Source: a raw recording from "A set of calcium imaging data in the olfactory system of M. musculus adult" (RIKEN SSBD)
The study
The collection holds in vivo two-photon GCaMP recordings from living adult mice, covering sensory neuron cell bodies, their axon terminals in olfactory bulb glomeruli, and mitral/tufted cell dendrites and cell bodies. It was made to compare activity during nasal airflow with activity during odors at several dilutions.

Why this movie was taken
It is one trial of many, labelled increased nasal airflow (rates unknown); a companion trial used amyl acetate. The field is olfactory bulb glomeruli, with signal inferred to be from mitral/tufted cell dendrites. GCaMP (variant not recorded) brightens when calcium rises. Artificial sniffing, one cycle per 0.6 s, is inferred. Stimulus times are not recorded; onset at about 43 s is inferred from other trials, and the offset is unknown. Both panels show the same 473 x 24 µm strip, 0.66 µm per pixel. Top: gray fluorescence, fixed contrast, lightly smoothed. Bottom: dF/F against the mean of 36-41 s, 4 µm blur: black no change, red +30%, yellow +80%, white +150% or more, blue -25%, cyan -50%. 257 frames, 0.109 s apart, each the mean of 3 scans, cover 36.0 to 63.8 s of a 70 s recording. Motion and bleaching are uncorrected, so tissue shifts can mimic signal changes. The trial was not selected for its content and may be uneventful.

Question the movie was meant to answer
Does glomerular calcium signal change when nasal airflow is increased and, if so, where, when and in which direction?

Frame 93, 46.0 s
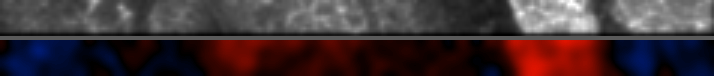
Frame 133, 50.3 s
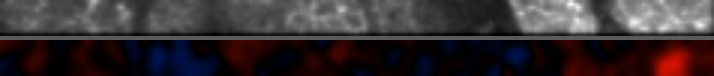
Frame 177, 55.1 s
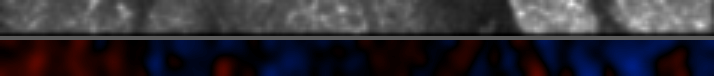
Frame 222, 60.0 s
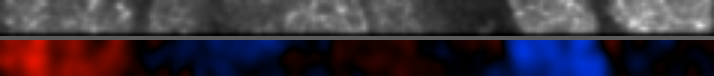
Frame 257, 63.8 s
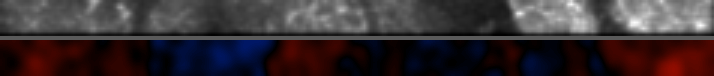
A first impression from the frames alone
The same patch of the outermost glomerulus is repeatedly active out of step with the rest. Seen: a patch at about the same place stands above its surroundings at 43.1, 50.2, 50.3, 52.6, 53.4, 55.0, 55.1, 55.8, 60.5 and 63.8 s, and at several of these the rest of the glomerulus is near or below baseline. At 58.2 s the whole glomerulus rises instead. Notes 7 and 8 treated it as one fading event; its recurrence suggests a stable compartment. Inference: it could be the tuft of one mitral or tufted cell, or a juxtaglomerular cell, with activity only partly coupled to its glomerulus. Sister cells are often regarded as strongly coupled through the tuft, so independence would be of interest.

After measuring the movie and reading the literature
One glomerulus contains a partly independent, sniff-timed patch
Inside one mouse olfactory glomerulus, a patch about 18 micrometres wide shares most of the slow activity of its surroundings but adds brief calcium rises timed to the sniff cycle, and a patch of the same shape appears in a second trial.

Mitral and tufted cells of one glomerulus receive input of one receptor type, and glomerular imaging usually averages them. Three things could not be tested with these files: which cell the patch belongs to, whether it lies in this glomerulus or just above or below it, and axial motion.

What is seen: in 11 of 11 measured frames the patch exceeds the left part of the same glomerulus, for example 0.31 against 0.05 at 50.3 s, and at 58.2 s both are high. These frames were selected by the first reader, and at 39.8 s the reverse occurs. The patch is not independent: it shares 75% of its variance with the surround in this trial and 60% in the companion. The remainder is the largest of any equal-size window in this glomerulus in 2 of 2 movies, and fitted in-plane motion predicts only about 2% of it. Its spatial map repeats at r = 0.97. It is the same glomerulus and animal both times.

The patch also carries the inferred 1.667 Hz sniff rhythm. Without any subtraction it is locked in both trials (20 and 0 of 2,000 block shuffles as large), and it is higher in the trough half-cycle of a strongly locked region in 31 of 46 and 39 of 46 cycles. Relative to that region, the raw patch is within 0.5 rad of antiphase in 6 of 6 windows, although the sniff clock starts differently in each trial. Against exclusivity, one of three surround regions is also locked near this phase in the companion trial, and subtraction enlarges the rhythm in the main trial.

The inferred explanation is a stable subset of processes, perhaps one tuft or a few. The main rival is an overlapping process or glomerulus edge at another depth. The core is narrow and the top edge falls over about 4 µm, which argues against broad haze but not against a thin foreign process. Strip regions elsewhere explain only 27% and 20% of the residual. Blur, averaging or the colour baseline could alter the size of the patch but not easily repeat its shape; folding of a heartbeat rhythm by frame averaging is unlikely but not excluded.

The nearest paper opened, PMC6597857, already shows that sister cell bodies of one glomerulus differ in inhalation timing. What remains is a neuropil patch of this kind, in one glomerulus over two trials. This glomerulus is not shown to be unusual, since other windows of the strip also have strong internal differences. No airflow effect is claimed. The probable source paper was not readable, so whether it shows this is unknown.

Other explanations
1. Overlapping structure just above or below, such as a process or edge of another glomerulus. FOR: different glomeruli here have different sniff phases, there is no z-stack, and a thin process of another unit would also look sharp. AGAINST: 73% and 80% of the residual is not explained by any of 7 regions elsewhere in the strip, but a structure outside the imaged strip is not excluded. Likelihood about 27%.

2. Sniff-linked axial movement. FOR: estimated x shift is sniff-modulated and axial movement is unmeasured. AGAINST: in-plane motion predicts about 2% of the residual; the sharpness correlations are -0.05 and -0.14. Likelihood about 6%.

3. Blood-flow shadow or electronic crosstalk. FOR: near antiphase to the strongly active region x 280-360, with negative correlations -0.44 and -0.20. AGAINST: crosstalk on a scan line should reach both sides of the patch; in the main movie none of 3 surround regions is locked. Likelihood about 6%.

4. Noise, colour scale or blur. Rejected by the gray-panel measurement and the repeat trial. Likelihood about 1%.

5. A response of the patch to airflow. Residual means: -0.049 before 41 s and +0.044 at 47-55 s in the airflow trial; +0.024 and +0.029 in the odor trial. One airflow trial and no stimulus record: not established.

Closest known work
NEAREST OPENED: PMC6597857 (passages): artificial inhalation and two-photon imaging in mouse; sister tufted and periglomerular cell bodies of one glomerulus differ in inhalation-linked latency and duration. Same: different sniff timing within one glomerulus. Differs: cell bodies, odor, 0.25 Hz. What is left as new here: a fixed patch in glomerular neuropil, seen in one glomerulus over two trials at about 1.67 Hz.

PMC5890244 (abstract only): sister M72 mitral/tufted cells differ in timing and sign. Differs: recordings of cells in awake mice.

PMC8270923 (passages opened): Xenopus; cites earlier separation of mitral cells by correlated activity and studies regional differences among axon terminals. Differs: species and presynaptic side.

PMC8059884 (passages opened): glomerular glutamate and calcium signals, sniff coupling differing by glomerulus and odor; no within-glomerulus patches in the passages read.

PMC7378796 (passages opened): sniff-locking in GCaMP6f signals at single-cell level; no sister-patch comparison in the passages read.

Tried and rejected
Phase-correlation registration left the correlations essentially unchanged. Gradient-based motion correction left the residual intact. Sharpness as a focus proxy showed little relation. Epoch means did not establish an airflow effect.

My first draft said that the surround is not sniff-locked. Tested region by region, that is true of 3 of 3 regions in the main movie but 2 of 3 in the companion, so the claim was narrowed. First-component size is not special to this glomerulus: x 230-330 has 29% and 46%, against 36% and 26% here, so I do not claim that this glomerulus is unusual.

PROCESSING: the colour panel's 4 µm blur can round or widen a patch, and its 36-41 s baseline can offset it; the gray panel avoids both but is lightly smoothed. Three-scan averaging gives about 9.2 frames per second, so rhythms near 7.5 or 10.9 Hz (possible heart rates) could in principle fold to 1.67 Hz. The same 1.666 Hz peak throughout most of the strip favours the sniff cycle, but no sniff trace exists. Processing could not easily make one fixed shape in two trials. The 28 s excerpt limits claims on slow changes.

